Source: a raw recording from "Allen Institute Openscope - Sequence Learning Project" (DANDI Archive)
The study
Head-fixed mice on a running wheel passively watch three 2 s natural movie clips (A, B, C) while two-photon microscopy images four visual cortical areas at two depths each. It asks whether neurons come to predict a learned sequence, and whether this is common to several areas.

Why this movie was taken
One of many recordings, not chosen for what it shows; it may be uneventful. Awake male mouse 686381 (119 days old, Cux2-CreERT2;Camk2a-tTA;Ai93), about 50 min into a training session with no earlier one on record. Anteromedial visual cortex (AM), 275 µm deep. GCaMP6f in upper-layer excitatory neurons brightens when a cell fires. Left: fluorescence, fixed contrast. Right: same field as dF/F against each pixel's median in this clip, 0% black to +34% white, more smoothed; flickering speckle is noise. Four raw frames averaged per frame, about 0.42 s apart, 0-59.32 s; pixels 1.2 µm; motion-corrected by the authors, no bleaching correction. A-B-C ends and random order begins at 6.8 s. Grey screen at 10.8, 18.8, 20.8, 50.8 and 58.8 s; clips otherwise. Running (3 s means): mostly 0-4 cm/s, but 10 at 21-24 s and 23 from 57 s.

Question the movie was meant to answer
Does activity in this field change with clip identity, grey screen, the switch to random order or running, and where and when?

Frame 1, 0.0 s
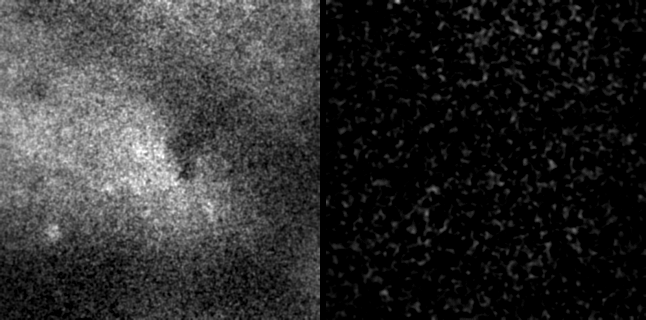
The tissue is anteromedial visual cortex, a higher area that receives input from primary visual cortex and, as known from other work, carries signals about movement and behavioural state as well as vision. Upper-layer excitatory neurons here express GCaMP6f: spikes open voltage-gated calcium channels, calcium binds the sensor, and a cell brightens within about a tenth of a second, then fades over several tenths as calcium is pumped out. Dendrites and axons packed between the cell bodies report the summed activity of many neurons as a diffuse glow.

The mouse, nearly still, is watching clips in fixed A-B-C order. The experiment asks whether these neurons respond to clip identity, grey screen, loss of the predictable order or running.

At this moment the network looks quiet. Unresolved neuropil supplies most of the fluorescence, with few distinct somata; one compact bright spot in the lower neuropil is probably a cell body or process with high resting signal. The dark wedge interrupting the glow is probably the shadow of a blood vessel, which absorbs light, so dimness there does not mean silent neurons. The dF/F view holds only scattered speckle without a soma-sized transient, though sparse or weak firing could be lost in this noise.

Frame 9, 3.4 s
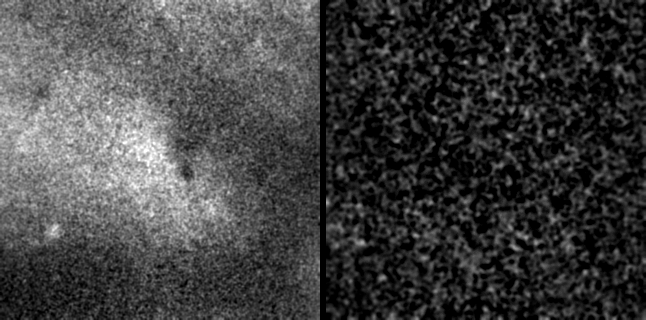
Two kinds of activity appear, one in a single cell and one across the field. A compact, probably somatic source in the upper right neuropil brightens at 2.1 s, drops close to the noise at 2.5 s, returns stronger at 2.9 s and has half faded by 3.4 s. The gap fits two brief bursts of spikes, each followed by calcium clearance, rather than one lasting event, while its neighbours stay in the noise.

As this cell fades, dF/F rises across almost the whole field at 3.4 s, without soma-shaped hot spots. Many axons and dendrites may be active together, reflecting shared input or a brief synchronous state in this nearly still mouse. With only one frame so far, a change in focus or illumination could also lift the whole field.

The cell first brightened 1.3 s into clip A and again as clip B replaced it at 2.8 s, and the diffuse rise came about 0.6 s into B. One occurrence cannot establish clip tuning. The compact bright spot noted earlier stays steady, consistent with high resting fluorescence.

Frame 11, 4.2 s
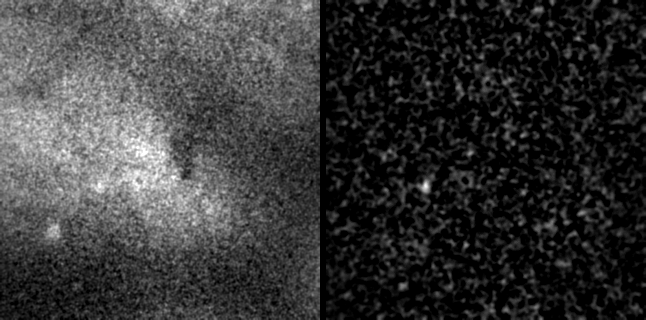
A second neuron has probably fired while the field-wide signal subsides. Diffuse dF/F stays raised at 3.8 s and falls back by 4.2 s, so the earlier rise was not a single-frame flicker. Its decay over several tenths of a second fits calcium clearing from many axons and dendrites after a brief shared input, although a small focus shift could still contribute.

At 4.2 s a compact, roughly soma-sized source brightens in the neuropil beside the vessel shadow, and the same spot stands out in raw fluorescence. It was not distinct at 3.8 s, so calcium rose within about one averaged frame, as expected from a short burst of spikes. Its neighbours stay in the noise, so it was not simply carried by the diffuse rise. It fires late in probable clip B, in a different place from the first cell, which suggests sparse activity, but one event cannot show clip preference.

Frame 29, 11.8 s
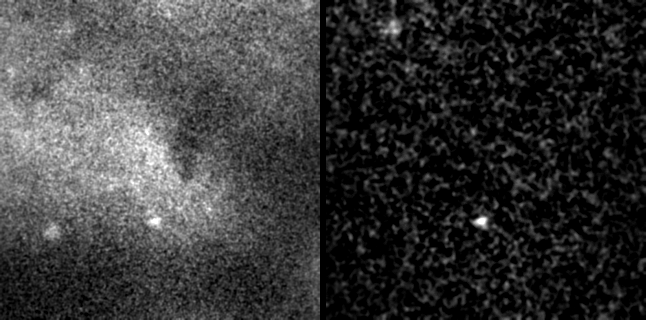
Sparse firing continues through the switch to random order and into grey screen, passing between different neurons. At 5.5 s, 0.7 s into clip C, a neuron near the left edge of the bright neuropil brightens and is still raised at 5.9 s. Another in the lower neuropil is strong at 5.9 and 6.3 s. Random order then begins at 6.8 s with a second C, and neither cell repeats. One cell at the lower margin of the bright neuropil begins to brighten at 8.0 s, jumps to the top of the dF/F scale at 8.8–9.3 s as clip A starts and is gone by 10.5 s. An upper right neuron is active from 9.3 to 10.1 s. At 11.8 s, 1 s into grey, a neighbour about 25 µm from the lower cell lights up while that cell stays dark, and a weaker source appears in the upper left. This could be spontaneous firing or a response to the clip's offset.

The diffuse signal is raised at 5.5–5.9 s in the ordered C, stays near its usual level after the unexpected C at 6.8 s, and is moderately raised at 8.8–9.3 and 11.8 s. No extra field-wide response to lost order is evident; if anything the first unexpected clip brought a smaller rise, but that is a single case.

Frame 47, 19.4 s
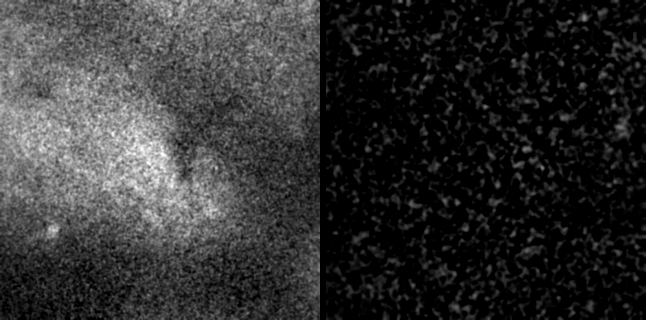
The grey-period cell fires again, then other neurons take over one at a time. Its calcium peaks at 12.2 s, falls by half at 12.6 s and recovers at 13.0 s, 0.2 s after clip C returns, before clearing by 13.9 s. A dip followed by a rise means renewed spiking, not slow clearance. The weaker upper-left source has cleared by 13.0 s.

At 13.5 s the left-edge neuron that fired at 5.5 s lights up again, once more 0.7 s into clip C. Two matching times hint that a feature of C drives it, although it stayed silent in the C at 6.8 s. A different left-neuropil neuron is weakly active at 15.1–15.6 s in clip A and dark by 16.0 s. At 18.5 s, late in the next A, an upper-left neuron reaches the top of the dF/F scale for a single frame and is sharp in raw fluorescence, as expected of a strong brief burst.

Diffuse dF/F peaks at 13.5 s, 0.7 s into C, but hardly rises in the two A clips and is very low at 16.4 and 18.5 s. It is back near its usual level at 19.4 s, 0.6 s into grey. The earlier grey-active cell is silent now, which weakens the idea of a reliable offset response.

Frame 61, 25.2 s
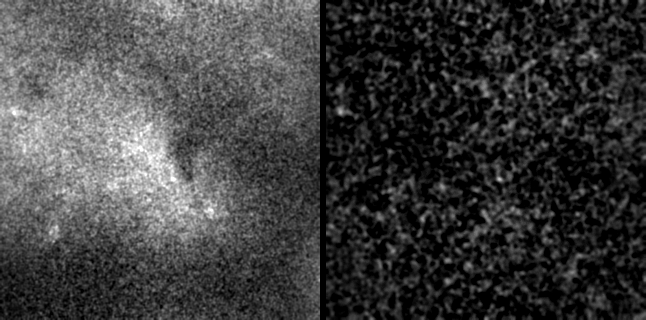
More neurons become active around this bout of running and the return of clips. A cell in the upper right is bright at 21.5 s, dips at 21.9 s, brightens again at 22.3 s and is gone by 22.7 s, so it probably fired twice in the second grey slot. As clip C begins at 22.8 s, a different right-hand cell is bright for one frame, and at 23.1 s three compact sources light together: two in the left neuropil, one of them already rising at 22.7 s, and one farther toward the upper middle. They fade by 24.4 s, as expected of brief bursts; the leftmost is active again at 24.8–25.2 s. Clip onset, running-related arousal or coincidence could each explain this grouping.

Diffuse dF/F climbs slowly through the first grey slot to a peak at 20.6 s, before this run, then sinks through the second, so grey holds no single level. Part of the rise was a localised patch at the right margin that persisted to 20.2 s. The glow rises modestly at 23.1–23.6 s after C begins, is low from 24.0 to 24.8 s and jumps at 25.2 s, 0.4 s into clip B, much as it did in the previous B. That jump comes after running slows, so the glow does not simply follow speed.

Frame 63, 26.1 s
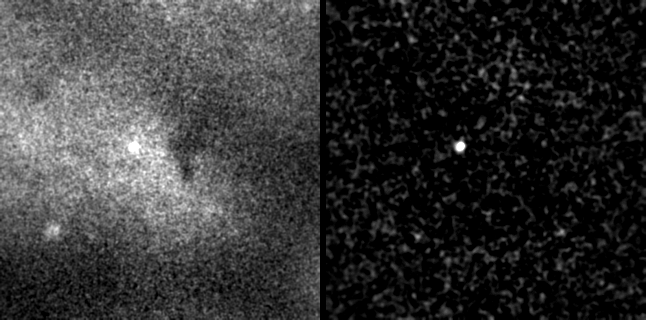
One neuron in the bright neuropil beside the vessel shadow fires strongly and keeps its calcium high. It is indistinct at 25.2 s, at the top of the dF/F scale by 25.7 s and still there at 26.1 s, when its soma stands out clearly in raw fluorescence. A single brief burst would probably have begun to fade by then, so the plateau suggests that spikes kept adding calcium about as fast as the cell cleared it, although the display saturates and averaging could hide a late-starting burst.

Diffuse dF/F, still raised at 25.7 s, drops by 26.1 s while this cell stays bright, so its signal is its own rather than a share of the field-wide glow. The leftmost cell has gone quiet and no neighbour joins in.

The firing starts about 0.9 s into clip B, the second clip since grey, after running has slowed. A feature within the clip could drive it, but the cell was silent in the earlier B at 2.8 s, so spontaneous firing or a delayed effect of running is not excluded.

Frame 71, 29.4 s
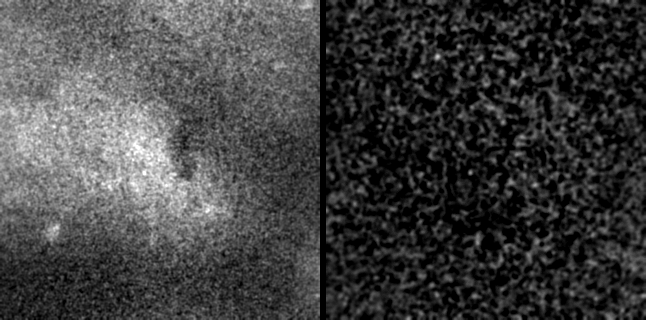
The strongly firing neuron stops and clears its calcium: its signal is smaller at 26.5 s, barely detectable at 27.3 s and gone by 27.8 s, a decay expected of GCaMP6f once spiking ends. At 28.2 s two distant neurons, upper left and upper right, brighten weakly together, standing out in raw fluorescence too. Both have left dF/F by 29.0 s, so activity stays sparse and brief.

The diffuse signal now appears to depend on which clip has started. It is low at 26.5 s, moderately raised at 27.3 and 27.8 s in clip C, very low at 28.6 s as C ends, then strong at 29.4 s, 0.6 s into clip B. All three B onsets so far have brought a strong rise within about 0.6 s; most C onsets bring a smaller one and A onsets little. Neuropil following the clip's content could explain this, and in other work V1 neuropil responds to gratings more reliably than neighbouring cells (PMC5519560). Light from the screen reaching the detector would follow clip content too.

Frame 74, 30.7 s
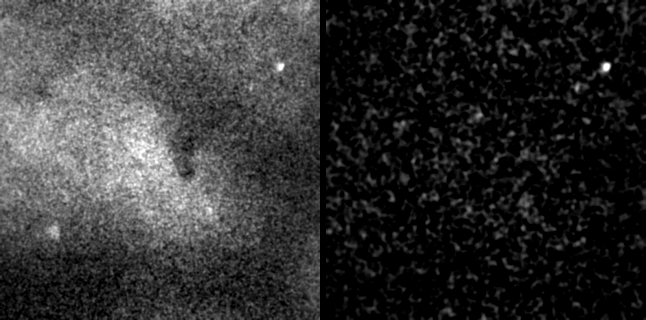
A neuron in the upper right starts a strong burst as the field-wide signal ebbs. It is at noise level in dF/F at 29.9 s, weakly raised at 30.3 s and at the top of the scale by 30.7 s, when it stands out sharply in raw fluorescence. Such a steep climb over two averaged frames suggests several spikes adding calcium faster than it clears. It lies where the upper-right cell brightened weakly at 28.2 s, so it is probably the same neuron. Two fainter spots, one close by and one nearer the middle, appear at 30.7 s but are not yet secure events.

Diffuse dF/F falls steadily from 29.4 s to about its usual level by 30.7 s, just before clip B ends, without the deep trough that closed the preceding C. A rise early in B and a slow decline within it recur as in the earlier B clips. The cell fires about 1.9 s into B, out of step with the glow, so clip content or spontaneous firing could drive it; running is slow.

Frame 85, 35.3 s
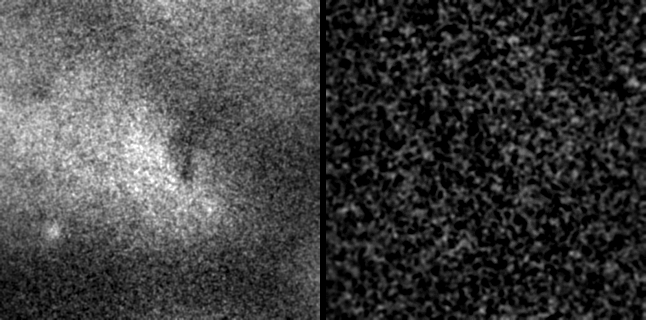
The upper-right neuron fires twice in about three seconds while its neighbours stay quiet. Its first burst is still strong at 31.1 s, has faded to a faint, soma-sized trace by 31.6 s and is gone by 32.4 s. At 33.7 s the same spot is again at the top of the dF/F scale and clear in raw fluorescence, then dark by 34.5 s. Clearance in between means renewed spiking. It fired at the end of clip B but 0.9 s into clip A, so it is not locked to one clip or one moment after onset; different image features or spontaneous bursting could explain both.

At 34.5 s a compact source at the lower margin of the bright neuropil and a fainter one farther left appear, neither distinct at 35.3 s.

Diffuse dF/F is raised at 31.1–31.6 s in clip C, hardly moves when A starts at 32.8 s, falls to its lowest yet at 34.5 s as A ends and is strong at 35.3 s, 0.5 s into clip B. The clip, rather than change itself, seems to set the rise. Dim and bright tissue gain similar amounts of light in this last step, whereas calcium signal should gain most where labelled tissue is bright, so screen light reaching the detector is a serious alternative.

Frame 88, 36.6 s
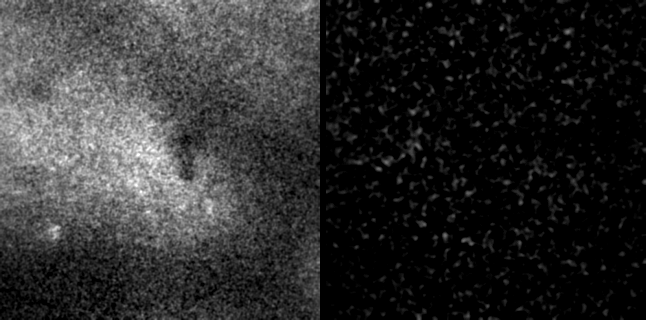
The field-wide signal stays raised for about a second of clip B and then collapses, while no neuron produces a secure soma-sized transient. Diffuse dF/F is high from 35.3 to 36.2 s and falls steeply by 36.6 s, just before clip A at 36.8 s. Sustained visual drive to the neuropil followed by its withdrawal could produce this. The upper-right neuron that burst twice stays silent, so the glow rises and falls without it.

The drop is harder to explain by calcium clearance alone. It is nearly complete within one averaged frame, and bright neuropil, the dim lower margin and the dim tissue right of the vessel shadow all lose about the same amount of light, so the fractional fall is larger where tissue is dim. Screen light reaching the detector would be added equally everywhere and vanish abruptly, so leakage now deserves as much weight as neuropil activity.

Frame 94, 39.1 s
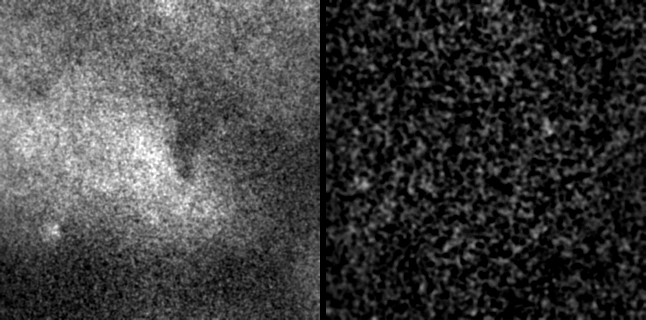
Left-neuropil neurons resume weak, sparse firing while the field-wide signal goes through another cycle. One compact source is faint at 37.4 s, clearer at 37.9 s, lost by 38.3 s and bright again in the same place at 39.1 s. Its return suggests repeated spiking by one cell. A second source nearer the centre of the neuropil appears at 38.3 s and is weaker at 38.7 s, as expected after a small calcium rise. Another lights up to the right of the vessel shadow at 39.1 s, but has only this frame behind it.

Diffuse dF/F rises briefly at 37.0 s as clip A begins, fades unevenly to low levels by 38.3–38.7 s, then jumps at 39.1 s, 0.3 s into clip B. The larger jump in B fits the clip dependence seen earlier. It includes the dim tissue as well as the bright neuropil, so its neural origin is still unproven.

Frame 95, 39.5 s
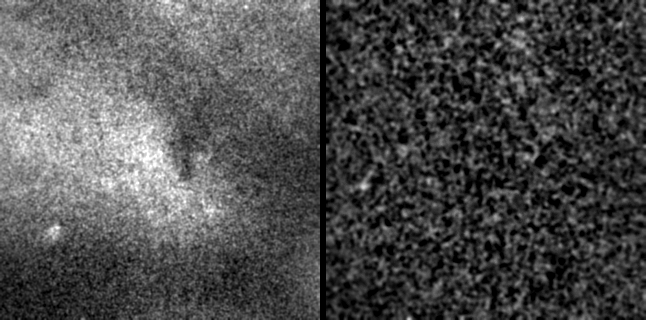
The field-wide signal climbs to its highest level so far while one left-neuropil neuron stays active. That neuron's compact source is still raised at 39.5 s, in the same place as at 39.1 s. This fits slow calcium clearance or a few added spikes, and makes its renewed firing more secure. The source to the right of the vessel shadow has gone, so it was either a very brief response or noise.

Diffuse dF/F is higher than at 39.1 s across the whole field, 0.7 s into clip B. Continued growth fits visually driven neuropil building up calcium, and this is the strongest of the five B rises, so the size is not identical each time. Yet since just before B began the dim lower margin has gained as much light as the bright neuropil, about 9% against 6% of its own brightness; it looks less raised in dF/F only because dim tissue is damped there. Equal gains are what screen light reaching the detector would give, so leakage remains at least as good an explanation.

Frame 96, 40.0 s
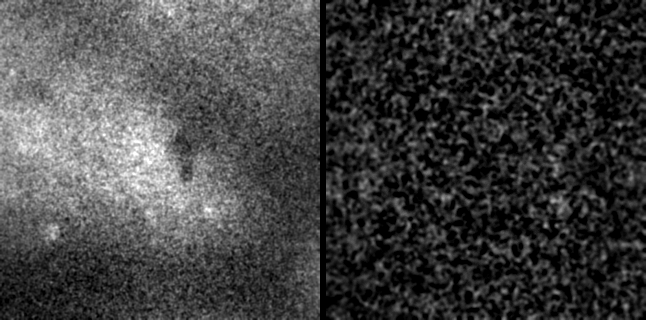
The field-wide signal begins to ebb and the active left-neuropil neuron falls quiet, leaving no secure firing event. That neuron's compact source is lost in the noise by 40.0 s, as expected if its spiking stopped and GCaMP6f signal decayed. A faint patch in the neuropil to the lower right of the vessel tip is too weak to call a burst.

Diffuse dF/F drops, most in the upper field, about 1.2 s into clip B and with that clip still playing, but it remains well above its usual level. The dim lower margin and the bright neuropil lose about the same fraction of their light, so this step does not separate neuropil losing shared drive from screen light growing dimmer. As in the previous B, the signal peaks in the middle of the clip and declines before it ends.

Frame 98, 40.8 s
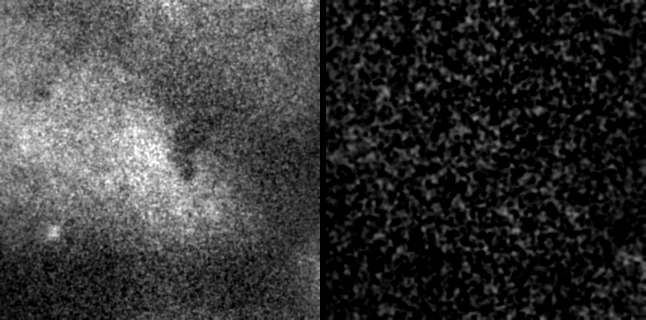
The field-wide signal settles to a slightly raised plateau, with no neuron producing a secure transient. The faint patch to the lower right of the vessel tip is gone by 40.4 s, so it was noise or a very weak response. A tiny spot near the top at 40.4 s lasts one frame. A weak patch at the lower right margin at 40.8 s is new and lies beside a faint structure in raw fluorescence, so it could be calcium in a process or tissue moving into focus.

Diffuse dF/F falls at 40.4 s and then holds at 40.8 s, when clip B gives way to A, about 2% above its usual level. It therefore does not sink to the deep trough that ended the previous B at 36.6 s, and the end of a clip does not by itself silence the glow. The dim lower margin loses slightly more light than the bright neuropil, which again leaves screen-light leakage open.

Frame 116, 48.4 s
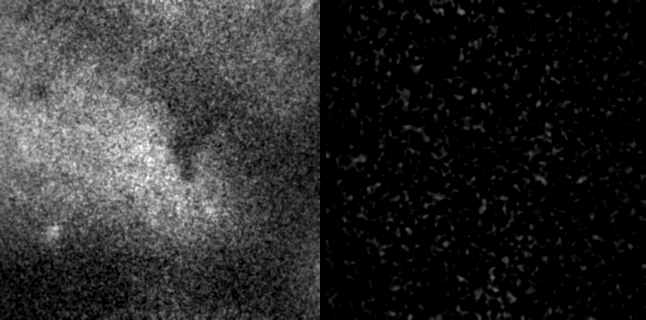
A few neurons respond early in clip C after a quiet run of three A clips. Two neighbours just below the vessel tip, absent at 46.7 s, are compact, soma-sized and sharp in raw fluorescence at 47.1 s, 0.3 s into C; both are gone by 47.5 s. A brief burst in each fits, though coincidence or two parts of one cell remain possible. At 47.5 s the left-edge neuron that fired at 5.5 and 13.5 s brightens strongly, fading at 48.0 s. All three of its events fall 0.7 s into clip C and none in any other stimulus, which makes a response to one feature of C likely, although several C presentations brought nothing. In other work nearly all AM and PM neurons preferred particular segments of a movie (PMC10619982). Running is slow, so locomotion is an unlikely cause.

Diffuse dF/F rises only briefly in the A clips, as at 42.9 and 45.0 s, then falls low by 44.6 and 46.3 s. It is raised longer at 47.1–47.5 s in C and very low again by 48.4 s. A weak patch at the lower right margin, seen at 40.8 s, is also present at 41.2 and 43.3 s, so it was probably not noise.

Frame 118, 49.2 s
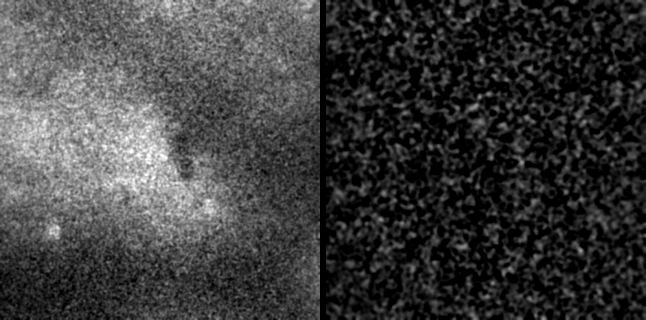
The field-wide signal rebounds from a deep trough as a second clip C follows the first, while local neurons are only beginning to respond. Diffuse dF/F is very low at 48.4 s, only slightly raised at 48.8 s, when the clip changes, and clearly higher across almost the whole field by 49.2 s. New visual input could recruit many axons and dendrites together within about 0.4 s, without strong firing in the local cell bodies.

The rise reaches the dim tissue right of the vessel shadow and the lower margin about as clearly as the bright neuropil. Evenly shared neuropil drive would give a similar fractional rise everywhere, but screen-light leakage would also lift dim tissue, so its source stays open.

The pair below the vessel tip does not fire again although the same clip has restarted, so clip C is not enough to drive it each time; its joint burst may have been spontaneous or an unreliable response. The left-edge neuron is faintly raised at 49.2 s.

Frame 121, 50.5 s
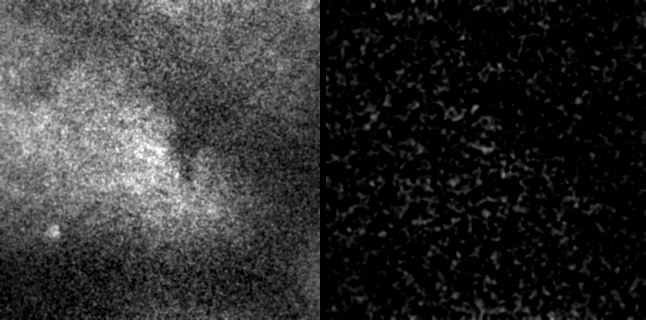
The left-edge neuron fires once more in clip C while the field-wide signal passes its peak and drains away. It is faintly raised at 49.2 s, stands out as a compact source in both dF/F and raw fluorescence at 49.6 s, leaves only a trace at 50.1 s and is gone by 50.5 s. A short burst followed by calcium clearance fits. It lies where a neuron lit up at 5.5, 13.5 and 47.5 s, and this burst again comes 0.7–0.8 s into clip C. Four events at one phase of one clip, and none elsewhere, make a feature of C the likeliest drive. The cell has missed four of the eight C presentations so far, so its response is unreliable.

Diffuse dF/F holds up through 49.6 s, then falls in two steps to a low level by 50.5 s, before grey screen at 50.8 s. The glow therefore wanes while the clip is still playing, rather than because grey removes the image. Bright and dim tissue lose similar amounts of light, which keeps screen-light leakage possible.

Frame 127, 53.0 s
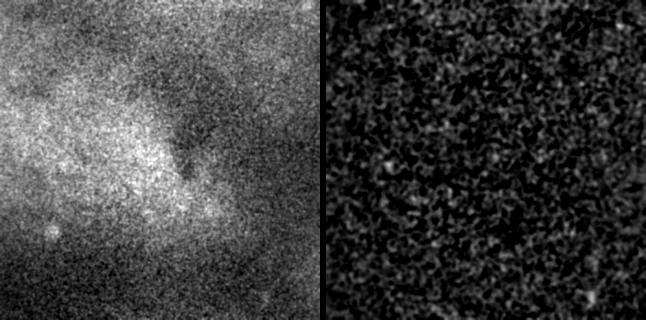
The network stays mostly subdued through grey screen, then its diffuse signal climbs as clip A begins. Diffuse dF/F rises slightly at 50.9 s, sinks by 51.3 s and stays modest afterwards, so removing the image brings no strong half-second rise like those in clips B and C. It is highest at 53.0 s, about 0.2 s into A at 52.8 s. Clip-driven neuropil could explain this, but so could screen light reaching the detector, and the signal was already creeping up by 52.6 s. The glow was similar during grey at 11.8 s and higher at 20.6 s, so grey does not hold it at one level.

A few neurons may still fire. A compact left-neuropil source lights up at 51.7 s and is gone by 52.2 s, when another brightens strongly at the upper margin and then fades; tissue shifting across that edge could contribute. At 53.0 s a different left-neuropil source appears, together with one low in the dim tissue toward the right. The latter lies tens of micrometres from the weak marginal patch of 40.8–43.3 s, so it is probably a separate cell or process.

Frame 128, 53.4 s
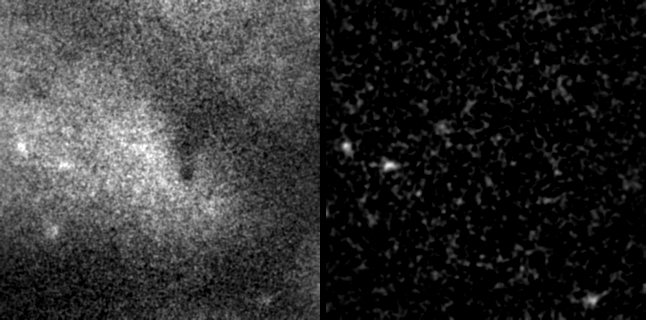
Two left-neuropil neurons and a source at the lower right are active together while the field-wide signal falls. The left-neuropil cell that appeared at 53.0 s is now brighter in dF/F and distinct in raw fluorescence, so its calcium is still building, which makes it a secure event. A second cell nearer the left edge joins it within one averaged frame, consistent with a short burst of spikes. The lower right source also persists and shows a short extension, so it could be a soma with a process. All three rise about 0.2–0.6 s into clip A, so shared visual input could recruit them, though coincidence remains possible and the many earlier A clips brought no such trio.

Diffuse dF/F drops sharply 0.6 s into the clip, when B and C clips were usually still high. Earlier A clips also gave at most a brief early rise, so the content of the clip, rather than the change itself, sets the glow, whether through neuropil or screen-light leakage. The glow falls while these cells brighten, so their signals are their own.

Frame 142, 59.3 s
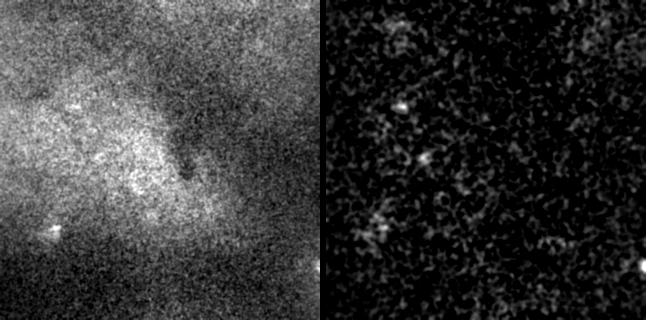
Several neurons become active as fast running continues into grey screen. At 57.6–58.1 s, late in clip A, a source toward the right margin brightens, and a left-neuropil cell joins it at 58.1 s. A second left-neuropil cell brightens at 58.9 s and is stronger at 59.3 s, when a third appears; both stand out in raw fluorescence, consistent with short bursts. Running-related arousal, clip offset or coincidence could explain them, and no further frames show how long they last. Other work finds that running can even reduce activity in anterior higher visual areas (PMC8967903), so recruitment is not a foregone conclusion. The steady bright spot in the lower neuropil also brightens and changes shape, and an intense source appears at the right edge. Those two are less secure, because running can shift tissue into focus or into the field.

Earlier, the three sources active at 53.4 s are gone by 54.3 s, as expected once firing stops and calcium clears. Diffuse dF/F is raised at 55.5 s in clip C and briefly at 57.2 s in A, and low as each clip ends, including 58.5 s despite running, which argues against speed alone setting the glow. It rises moderately by 59.3 s in grey. Neuropil recruited by running could do this; so could screen light, if grey is brighter than the end of clip A.

